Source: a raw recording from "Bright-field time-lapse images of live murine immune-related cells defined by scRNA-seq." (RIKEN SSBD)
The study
The depositors filmed single live mouse cells in bright field, isolated each with an automated cell picker and profiled it by single-cell RNA sequencing, which gave its type. One set covers three cell lines (T cell, leukemia, hematopoietic progenitor); another covers primary blood CD4+ T, CD8+ T and B cells.

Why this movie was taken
It is one of many recordings in a collection pairing images of live cells with a sequencing-based type. This cell was assigned to the hematopoietic progenitor line; the three lines were apparently imaged as a mixture (inferred from the file name). No treatment, stimulus or control is recorded; medium, temperature and substrate are unknown. Greyscale transmitted light, Nikon Ti2-E inverted microscope, 20x objective, one focal plane, no reporter: brightness is optical contrast and depends on focus. 30 frames, 1 min apart, 0 to 29 min. The field is a 32 x 32 µm crop, enlarged 4x from 100 x 100 px (0.08 µm per pixel as shown; true sampling 0.32 µm), with fixed contrast and no averaging. The crop appears re-centred on the cell in each frame, so travel cannot be read. Any other cell in view would be of unknown type.

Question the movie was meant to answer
No specific question is recorded for this cell; what do its shape, size, outline and internal texture look like over 29 min, and do they change?

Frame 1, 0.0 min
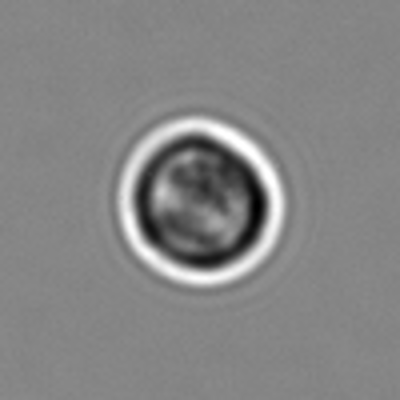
A single mouse hematopoietic progenitor-line cell is resting as a nearly round body about 11-12 µm across, with no other cell in contact. Blood progenitors generally grow in suspension: with few adhesions to pull against, the actomyosin cortex beneath the plasma membrane holds them close to a sphere. Local imbalance between cortical tension and internal pressure can flatten, ruffle or bleb that surface within minutes. Such cells typically carry a large nucleus in a thin rim of cytoplasm packed with ribosomes and mitochondria.

Nothing here is stimulated. The recording asks how much shape, size and internal organization vary spontaneously over 29 min in a cell whose identity was later read from its RNA.

At the start the cell has a continuous, sharply refracting margin and no long protrusion, uropod, cleavage furrow or cluster of blebs, which suggests an intact membrane. Its cortex is not perfectly even: one flank is flattened between two blunt corners, probably a local difference in cortical tension or a slight surface contact. The mottled interior shows darker patches separated by lighter areas, probably nucleus and organelles overlapping in projection; without a label, I cannot assign a nuclear boundary or cell-cycle stage. The thick dark-and-bright rim is largely refraction, not a measure of cytoplasm thickness.

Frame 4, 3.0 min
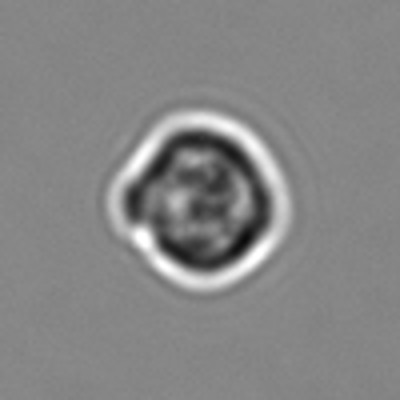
The cell has begun to break its near-spherical symmetry, so its cortex is actively changing rather than holding a resting shape. The flattened flank seen at the start evened out within a minute, making a lasting contact there less likely. By 2 min a different flank had flattened and the cell was slightly oval. By 3 min that same flank carries a blunt lobe a few micrometres wide and about 1 µm high, with a sharp notch on one side and a straight shoulder on the other.

Probably the cortex weakened or detached locally and internal pressure pushed cytoplasm out as a bleb, or actin assembly drove a broad protrusion. Blebs in other cells expand within about 10-30 s (PMC4632591), too fast for this sampling. The notch may mark tighter cortex at the lobe's base. The interior mottling changed completely in the first minute, fitting organelle movement or the cell rolling, but from 1 to 3 min part of the pattern carried over with little turning. So the lobe probably formed on this flank rather than rolling into profile. One lobe on an otherwise continuous margin does not indicate cell death.

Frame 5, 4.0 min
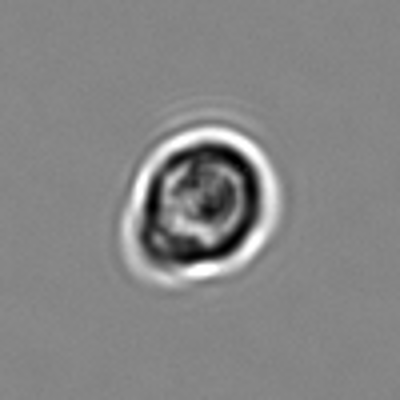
The cell still carries its lobe a minute later, and the lobe has become a broader, blunt bulge about 6 µm across at its base, giving the cell a front-and-back asymmetry. It now lies roughly an eighth of a turn around the outline, with the sharp notch on the same side and the shoulder on the other. The internal mottling best matches its pattern at 3 min when turned through about the same angle, so the simplest reading is one persistent lobe carried round as the whole cell turned in the plane. The match is only moderate, so creep of the base along the cortex, or retraction and replacement between frames, cannot be excluded. Mottled texture now reaches the bulge, so cytoplasm, perhaps with organelles, probably flowed in as cortical tension squeezed the rest of the cell.

Away from the bulge, a rounded, patchy domain edged by a paler band has become distinct and may be the nucleus. The body's profile is narrower, about 9-10 µm, but the thicker rim and extra outer ring point to a focus or orientation change, so this is not evidence of volume loss.

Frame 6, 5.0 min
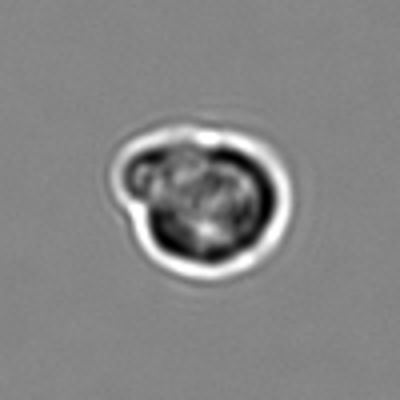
The cell is pushing out a larger, better-defined lobe, now about 8 µm across its base and about 2 µm beyond the body. It sits roughly a fifth of a turn from its 4 min position, back in the opposite direction to the previous minute's shift. Mottled texture runs into it without a dark boundary, so cytoplasm probably fills it through a wide neck, driven by pressure from the contracting cortex. A small pale, curved structure near the tip resembles the pale spot in the lobe a minute earlier; it may be a carried vesicle or organelle, which would favour one persistent lobe.

Whole-cell turning alone fits less well than it did at 4 min, because the lobe grew and the interior did not rotate with it as a rigid pattern. In some other rounded cells a bleb can travel steadily around the circumference as cortex rebuilds on one side and detaches on the other, but the reversal here speaks against such one-way travel. A new bleb beside the old one, or tumbling, remains possible at this sampling. The rounded domain I suggested might be nucleus is no longer distinct, weakening that reading.

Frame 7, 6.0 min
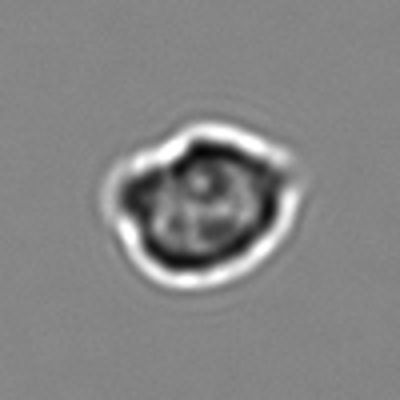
The cell has narrowed its large lobe and started a second protrusion on nearly the opposite side, so its single front-and-back asymmetry has become a two-ended, lemon-like shape. The older lobe stays on roughly the same flank and still reaches about 2 µm beyond the body, but narrows to about 6 µm at its base. Its broad shoulder has become an indentation and the notch on the other side has almost smoothed out. Mottled texture has largely left it, so cortex rebuilding at the base probably squeezed cytoplasm back into the body, although the tip has not yet been pulled in.

The new protrusion is a small point, 1-2 µm high. The refracting rim fades at both tips, which suggests thin edges or edges out of focus rather than a broken membrane. Blebs or thin actin-driven ruffles could both look like this. Two separate sites show that the cortex can yield in more than one place at once. With no furrow between them, there is no sign of division. A new ring-like spot in the body may be a vesicle, but I cannot link it to the earlier pale structure.

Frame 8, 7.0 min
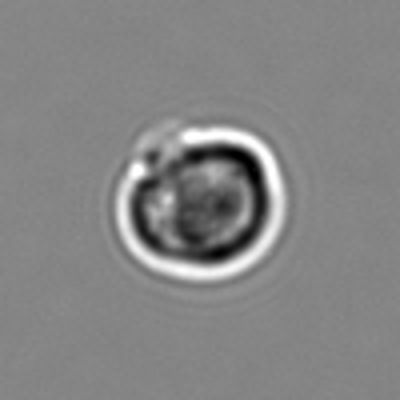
The cell has pulled in both protrusions within a minute and rounded up again, while one patch of its surface puts out a thin, low-contrast veil. The body is back to about 11 µm across, so tension has probably evened out over most of the cortex. The veil spans about 4 µm of the margin and reaches 1-2 µm outward, roughly an eighth of a turn from the older lobe. That lobe may have been remodelled or turned into a new orientation, or this may be a new site.

Its weak refraction suggests a thin, probably actin-driven ruffle more than a thick, cytoplasm-filled lobe, though a clear or out-of-focus bleb could look similar. The strong rim breaks off there, but the faint outer edge and the unchanged body size give no sign of rupture.

Inside, a rounded, darker domain about 6 µm across has appeared, with paler, granular material toward the veil. This revives the possible nucleus reading from 4 min, with organelles gathered beside it, but focus or rotation could also have brought it into view.

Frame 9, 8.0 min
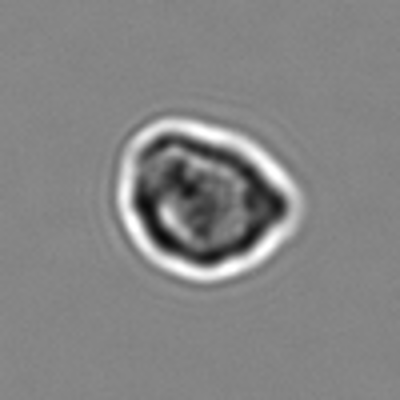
The cell has lost its rounded shape again within a minute, drawing out into a wedge with a blunt end where the veil was and a tapered tip well around the outline from it. A thick, refracting margin now lies about where the veil's faint edge had been, and mottled texture reaches it. So cytoplasm probably filled the protrusion rather than the cell simply withdrawing it. This makes a membrane lobe that filled and rebuilt its cortex as plausible as the actin ruffle I favoured at 7 min, though turning or refocusing could also restore the rim.

The new tip extends 1-2 µm, with a faint edge like those at 6 min, and shallow dents flank a neighbouring corner. Tension probably differs from patch to patch, squeezing cytoplasm toward both ends; neither yet acts as a stable front.

The rounded dark domain has given way to dark patches and a pale peripheral crescent, which again weakens the nucleus reading.

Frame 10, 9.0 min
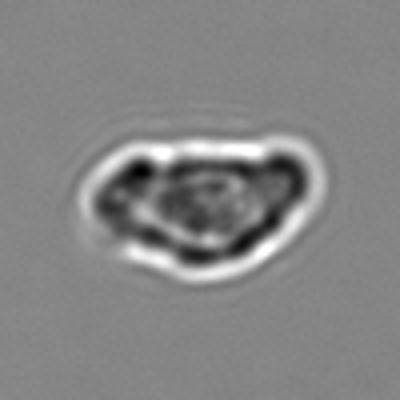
The cell has stretched into its most elongated shape so far, about 17 µm long and 9 µm across the middle, with a lobe at each end. The tapered tip seen at 8 min has probably swelled into the rounded lobe now at that end, while the blunt end has extended into a larger one. Its projected area has grown by about a fifth. That is roughly what a sphere drawn out to this length at constant volume would show, so the growth favours redistribution of cytoplasm over swelling, although flattening or turning could contribute.

The straight flank between the lobes and the small notches at their bases suggest a tense cortex pressing cytoplasm outward at both weaker ends. Actin assembly could also drive them; the larger lobe's rim fades at one corner, as if its edge were thin there. With two competing ends, the cell still has no single front. Its middle remains widest, so this is not a cleavage furrow.

An oval, patchy domain bordered by paler material now occupies the middle. It could be the nucleus staying central while softer cytoplasm enters the lobes, but it remains unlabelled.

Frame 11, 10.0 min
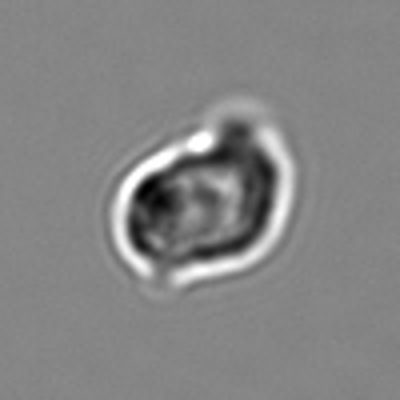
The cell has drawn both large lobes back within a minute and returned to a compact body about 12 by 10 µm, while two narrower protrusions mark nearly opposite points on its surface. Cortex probably reassembled around the lobes and contracted, returning their cytoplasm to the body.

The larger protrusion reaches about 2-3 µm beyond the body through a gap in the refracting rim about 4 µm wide. Dark cytoplasm continues into its neck beneath a pale, smooth cap, which favours a pressure-driven bleb through weakened cortex, though a thin or out-of-focus actin ruffle could look similar. The smaller gap carries only a faint cap about 1 µm high. These outer edges and the well-kept body argue against rupture.

The new two-ended axis is turned by roughly 60° from the old one, so these may be shrunken remnants on a turned cell or fresh sites. The oval central domain has become a paler, irregular patchwork, leaving the nucleus unresolved.

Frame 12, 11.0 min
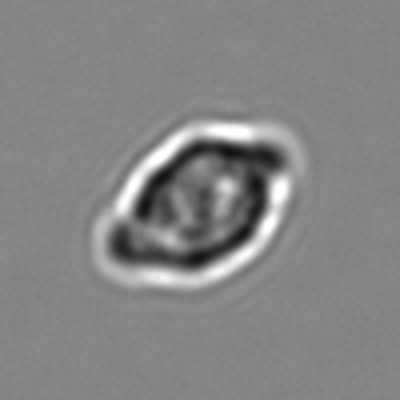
The cell has swung its balance from one end to the other: the site that carried only a faint cap at 10 min is now the bigger lobe, about 5 µm wide and 2 µm high, while the formerly larger protrusion has shrunk to a low bulge. The body has stretched again to roughly 16 by 10 µm. Cortex probably tightened at one site as the opposite one yielded, so internal pressure drove cytoplasm into the second lobe. Its dark, mottled filling, restored refracting margin and notch at the base fit a bleb rebuilding its cortex, although actin-driven growth remains possible.

Both lobes lie about 35° around the outline in the same direction, but the internal mottling largely keeps its place, turning by no more than about 10°. The cell body therefore did not turn as a rigid whole. The paired sites probably crept together along the cortex, or closed and reopened beside their old positions. The older lobe's rim is still weak, but nothing suggests rupture, and neither end has become a stable front.

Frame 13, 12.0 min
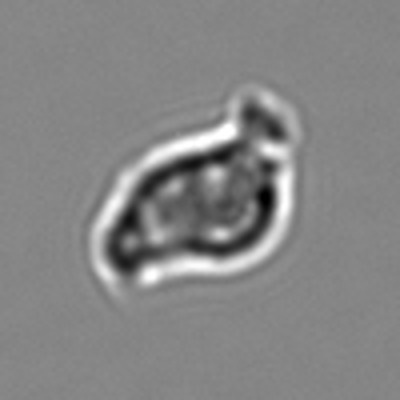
The cell has reversed its balance again: the bulge that had shrunk by 11 min is now its most sharply defined protrusion, about 5 µm across and standing roughly 4 µm off the body. Its neck is only about 2 µm wide, with a deep, refracting cleft on one side and a corner on the other. Dark material runs through that neck, so the protrusion is probably still attached and filling with cytoplasm. A head wider than its neck fits a pressure-driven bleb through a small cortical gap better than a broad actin ruffle, although this could also be an overlapping fold.

The opposite lobe has narrowed to a tapered end with a weak rim at its tip, and the flank beside it is now concave. Contraction there may have pushed cytoplasm toward the new bleb. A small pale spot in that end may be a vesicle. Both ends have moved part of the way back around the outline, by about 10-20°, opposite to the previous minute's shift, while the interior again keeps much of its pattern almost unturned. The sites therefore rock to and fro on the cell surface rather than travelling steadily in one direction. The small protrusion does not indicate division.

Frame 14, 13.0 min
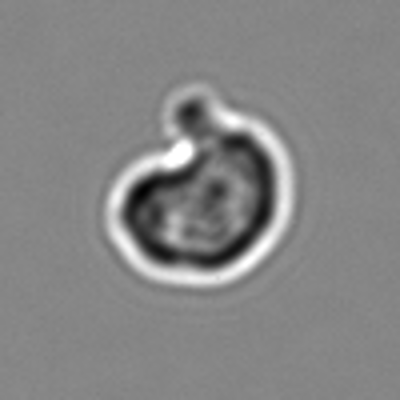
The cell has collapsed its two-ended shape into one-sided asymmetry: the tapered end has been drawn in, the concave flank has filled out, and a continuous refracting margin now covers that side. The body is shorter and broader, about 15 by 11 µm, so cortex probably reassembled at the weak tip and returned its cytoplasm to the body.

The remaining protrusion stays about 4 µm across, with a rounder head, and sits roughly 45° farther around the outline. Grey material still runs through its narrow neck, so it is probably attached. The deep cleft has switched to the opposite side of the neck, while the former cleft side is now a smooth shoulder. Simple turning in the image plane cannot explain that switch. A bleb whose base creeps as cortex rebuilds behind it could, as could a new neighbouring bleb or the cell rolling over.

A small dark spot lies within a paler, rounded central domain, possibly a nucleolus in the nucleus, but the pattern has proved too changeable to rely on.

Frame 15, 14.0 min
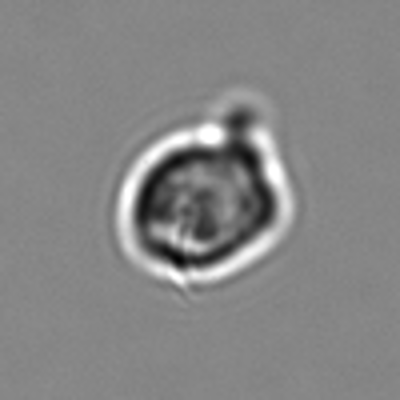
The cell is rounding up again around a single remaining protrusion, which is losing prominence. The indented flank beside it has filled out and the deep cleft has opened into a smooth, well-refracting shoulder, so tension has probably evened out there. The opposite side of the neck has instead flattened and dented slightly.

The protrusion sits about 25-30° back around the outline, undoing part of the previous minute's shift and moving away from the old cleft, while a pale internal patch near the far margin stays roughly in place. This leans toward movement of the bleb base along the cortex rather than whole-cell turning, but the rest of the interior matches too poorly to be sure, and a new neighbouring bleb or rolling remains possible. Its dark core has shrunk beneath a faint cap about 3 µm high, so cytoplasm may be draining back through the narrow neck, or the tip has left focus.

The central pale domain persists, with two dark patches, modestly supporting a nucleus with nucleoli. Sharp slanting lines cross the far margin and run just beyond it. They could be a thin surface fold or fine process, or an optical effect; the margin on either side is intact, so they are not good evidence of a tear.

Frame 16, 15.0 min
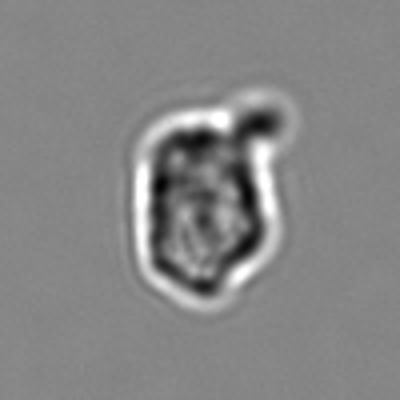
The cell has reversed its brief rounding and stretched to roughly 16 by 11 µm, probably because contracting cortex along its sides pressed cytoplasm toward both ends. Both long flanks are now straight, and the far end tapers to a blunt tip with a small notch beside it and a weak rim, so a second yielding site may be forming opposite the protrusion.

The protrusion has refilled rather than drained away: its core is darker and larger, continuous with the body through a narrow neck, and its head leans over one flank. My 14 min suggestion of lasting retraction therefore did not hold. The neck stays close to its earlier place, favouring one persistent bleb, though refocusing could also darken the core.

The slanting lines across the margin have gone without visible damage, which fits an optical effect or a short-lived fold or process and argues against a tear. The rounded central domain has given way to streaks converging toward the tapered end, perhaps organelles drawn along the stretched body, so the nucleus reading weakens again.

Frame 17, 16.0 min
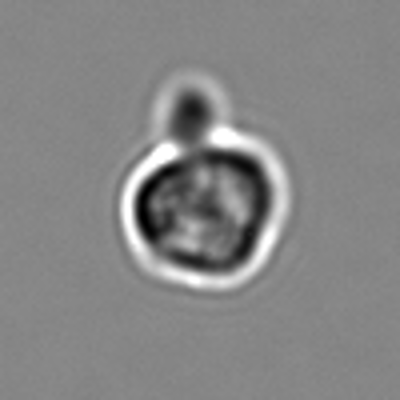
The cell has rounded up again, but this time it has kept its protrusion. The body has shortened from about 16 to 12-13 µm, and the tapered far end and its notch are gone beneath a smooth, continuous margin. The second yielding site I suggested at 15 min therefore did not develop, probably because the cortex firmed up there and tension evened out.

The protrusion now stands upright as a knob reaching about 4-5 µm, with a core about 3 µm wide, perhaps taking some cytoplasm from the closing end. Paler material still bridges its roughly 2 µm neck, so it is probably attached. If it is the same structure seen since 12 min, it has lasted at least 4 min, longer than typical blebs, which in other cells expand for 10-30 s and retract over 1-2 min (PMC4632591). A tight neck may slow drainage, or this may be a more stable, uropod-like tail.

It sits about 40° around the outline from its last position, and the interior pattern appears to have turned roughly 30° the same way. Turning of the whole cell probably explains most of the move, though the match is moderate and the body changed shape as well. The knob's softer core may simply be out of focus. The interior is again a patchwork without a clear nucleus.

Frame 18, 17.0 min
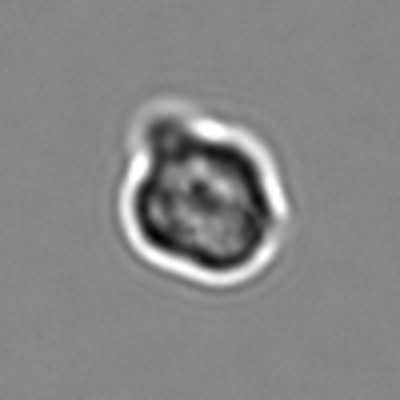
The cell is taking its knob back into the body: the protrusion has shortened from about 4-5 to 2-3 µm, and its neck has opened into a broad base about 4 µm wide. Mottled cytoplasm now runs into it without the pale bridge seen at 16 min, strengthening the case that it was attached throughout. Cortex rebuilt around the lobe probably contracted and pushed its contents back, although tilting toward the viewer could also shorten it. Its loss of height within a minute weakens my suggestion of a stable, uropod-like tail.

The base has shifted about 20° around the outline, and the interior pattern has turned about 30° in the same direction, one of the clearest matches between successive minutes. The whole cell therefore probably turned in the plane and carried the shrinking knob with it. This strengthens the case that it is the knob of a minute earlier rather than a new one.

Well around the cell, a corner has sharpened where the refracting rim fades, and another flank has dented slightly. Tension may be redistributing toward a new yielding site, although the tapered far end at 15 min came to nothing.

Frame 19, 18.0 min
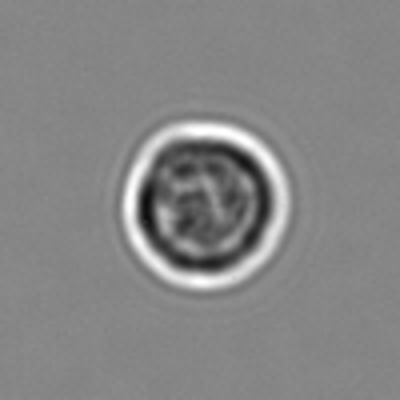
The cell has taken its last protrusion fully into its outline and rounded up, ending, at least for now, the asymmetry that began around 3 min. Cortex has probably re-formed across the weak patch and evened out its tension, pressing the lobe's cytoplasm back into the body. The margin is continuous and nearly circular, about 11-12 µm across as at the start, so the shape changes have left no obvious lasting volume loss or membrane damage. A slight flattening and weaker dark rim near the former lobe may mark its base. A protrusion now pointing along the viewing axis could also be hidden.

The sharpened corner and dented flank at 17 min have smoothed out, so no new yielding site followed there.

Inside, a rounded, patchy domain about 7 µm across, bordered by a pale arc, fits a large progenitor nucleus. The arc follows the rim closely, however, and may be partly refraction; the dark patches cannot be identified as nucleoli.

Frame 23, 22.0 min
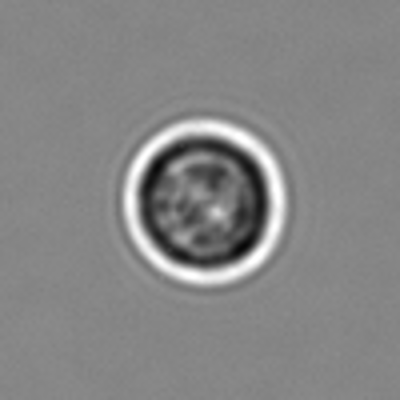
The cell has held its rounded state for four minutes, its longest spell without a protrusion since about 3 min. Its cortex has probably regained fairly even tension and firm attachment to the membrane, so internal pressure finds no weak patch to push through. One flank was still slightly straightened at 19 min, with a small break in the rim, and shallow corners remained at 20 min. These faded without bulging, leaving a nearly circular margin by 22 min, still about 11-12 µm across. A protrusion hidden along the viewing axis at 18 min is now less likely, since none has come into profile.

The interior still rearranges every minute, so this quiet is confined to the surface. Organelles may be moving, or a round cell may be rolling without altering its outline. The domain bordered by a pale arc at 18 min did not persist as a distinct structure, so the nucleus remains unresolved. Rounding can also precede mitosis, but I see no aligned chromosome plate or enlargement to support that.

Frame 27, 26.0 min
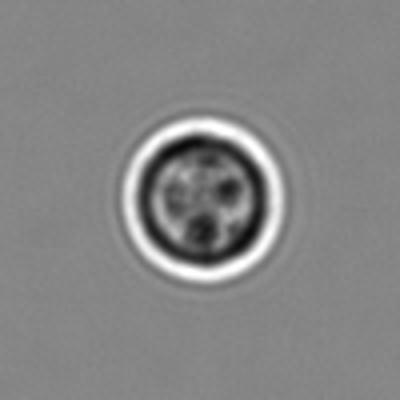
The cell keeps its rounded state, now about eight minutes without a protrusion, but its cortex is quieter rather than fully still. One flank begins to straighten at 23 min beside a blunt corner and is clearly flattened by 24 min, then fills out again with only faint corners left. No lobe forms at either edge. Tension probably still varies from place to place, while the cortex now stays strong enough, and attached firmly enough, to contain the pressure. Diameter remains about 11-12 µm.

The interior changes more: by 26 min the cell shows two compact dark bodies, each roughly 2-3 µm across, in paler surroundings. Several dark patches at 24 min and a single strong one near the margin at 25 min do not trace reliably into this pair, so organelles may be moving, or the cell rolling or shifting focus. The bodies could be nucleoli, dense chromatin or vesicles. Without shrinkage or renewed blebbing, they are not good evidence of apoptosis, nor do they form a mitotic plate.

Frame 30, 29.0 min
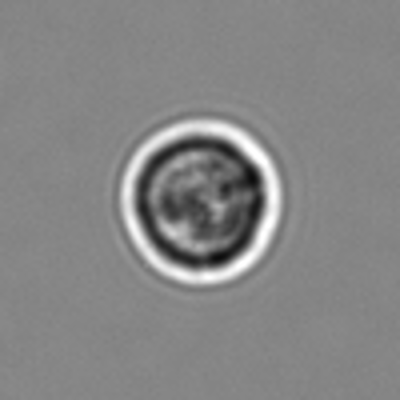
The cell's cortex is slightly less even as the recording ends, but no protrusion has formed. The margin stays nearly circular through 28 min, with only a shallow corner at 27 min. By 29 min, two flattened stretches flank a low, blunt bulge about 4-5 µm wide, and the outline departs from a circle by only about 0.2 µm. Tension may have risen on either side of a slightly weaker patch. The unevenness is no greater than at 19 and 24 min, which faded within a minute or two, and the cell is less oval than at 2 min, just before its first lobe. So this may be an ordinary fluctuation of a quiet cortex rather than the start of a new active phase.

The two compact dark bodies are gone by 27 min, which makes stable nucleoli or condensed chromatin in a fixed orientation less likely. A pale band crossing the cell at 28 min has also dispersed a minute later, leaving the nucleus unresolved.

Overall, the cell protruded for about 15 minutes, then stayed rounded for about 11, returning to a diameter near 11-12 µm. Its shape therefore varied reversibly without any recorded stimulus, division or sign of death.

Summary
A blood progenitor in suspension is held round by its contractile actomyosin cortex, which contains internal pressure; where the cortex thins or detaches, or where actin assembly pushes, the surface can protrude. This cell began nearly spherical, about 11-12 µm across, and broke symmetry at 2-3 min. From 3 to 17 min its outline changed every minute: a single lobe grew until 5 min, a thin veil appeared at 7 min, and lobes formed at both ends at 9 min, stretching the cell to about 17 µm. Dominance switched between opposite ends at 10-12 min, and a narrow-necked knob stood out from 12 to 16 min before broadening at 17 min. The protruding sites rocked to and fro around the outline rather than circling one way. At 3-4 and 16-17 min the interior turned with the protrusion, so the whole cell probably turned; at 10-12 min it did not, so the sites probably moved along the cortex. Contraction of rebuilt cortex probably returned the knob's contents to the body. By 18 min the cell was round again and stayed so to the end, apart from slight flattening. Pressure-driven blebbing fits most of the lobes, but neither cortex nor actin was labelled.

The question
The movie answers the question partly: clearly for outline, less so for size and internal texture. The outline alternated between near-circular (0-2, 18-29 min), one-lobed (3-5, 13-17 min) and two-ended (6, 8-12 min), so a single snapshot would misrepresent this cell. Size shows no lasting change: the rounded profile was about 11-12 µm across at 0, 18 and 29 min. Projected area rose by about a fifth when the cell was longest, roughly as expected at constant volume, although volume was not measured. Internal texture stayed mottled; it often rearranged between frames, even while the surface was quiet, but at times carried over for a minute or two. No nuclear boundary could be followed. Shape dynamics alone do not mark a progenitor. Of three other cells of this line in the collection, one kept a knob throughout, one formed short lobes on and off and one stayed round. A T-cell-line cell also alternated between large lobes and rounding, while a leukemia-line cell stayed round with fine projections on one side. These are too few cells to define each line.

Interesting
1. The cell switched from about 15 min of protruding to at least 11 min of rounding. This could reflect spontaneous changes in contractility or membrane-cortex attachment, or recovery from handling. The switch is clear; its cause is unknown, and alternation in a T-cell-line cell suggests it is not special to progenitors. Hours-long imaging of many cells with myosin and ezrin reporters, with and without ROCK inhibition, would test this.

2. Opposite ends traded dominance at 10-12 min, as if competing for a shared pressure or a polarity signal. Modelling of bleb retraction suggests that pressure changes as one bleb contracts could start another (PMC4632591). I am moderately sure of the pattern, but it covers only a few frames. Imaging every second in 3D with cortical actin and active RhoA or Rac reporters could show whether one end's contraction precedes the other's growth.

3. A narrow-necked knob seen from 12 to 16 min, longer than the roughly 1-2 min that blebs take to retract in other cells (PMC4632591), was apparently reabsorbed. It might be a slowly draining bleb, a transient uropod or successive blebs. Continuity is uncertain, but another cell of this line carries a similar knob through all 29 min, so such knobs can be long-lived. Fast membrane and actin imaging, with CD44 or PSGL-1 as uropod markers, would distinguish these.

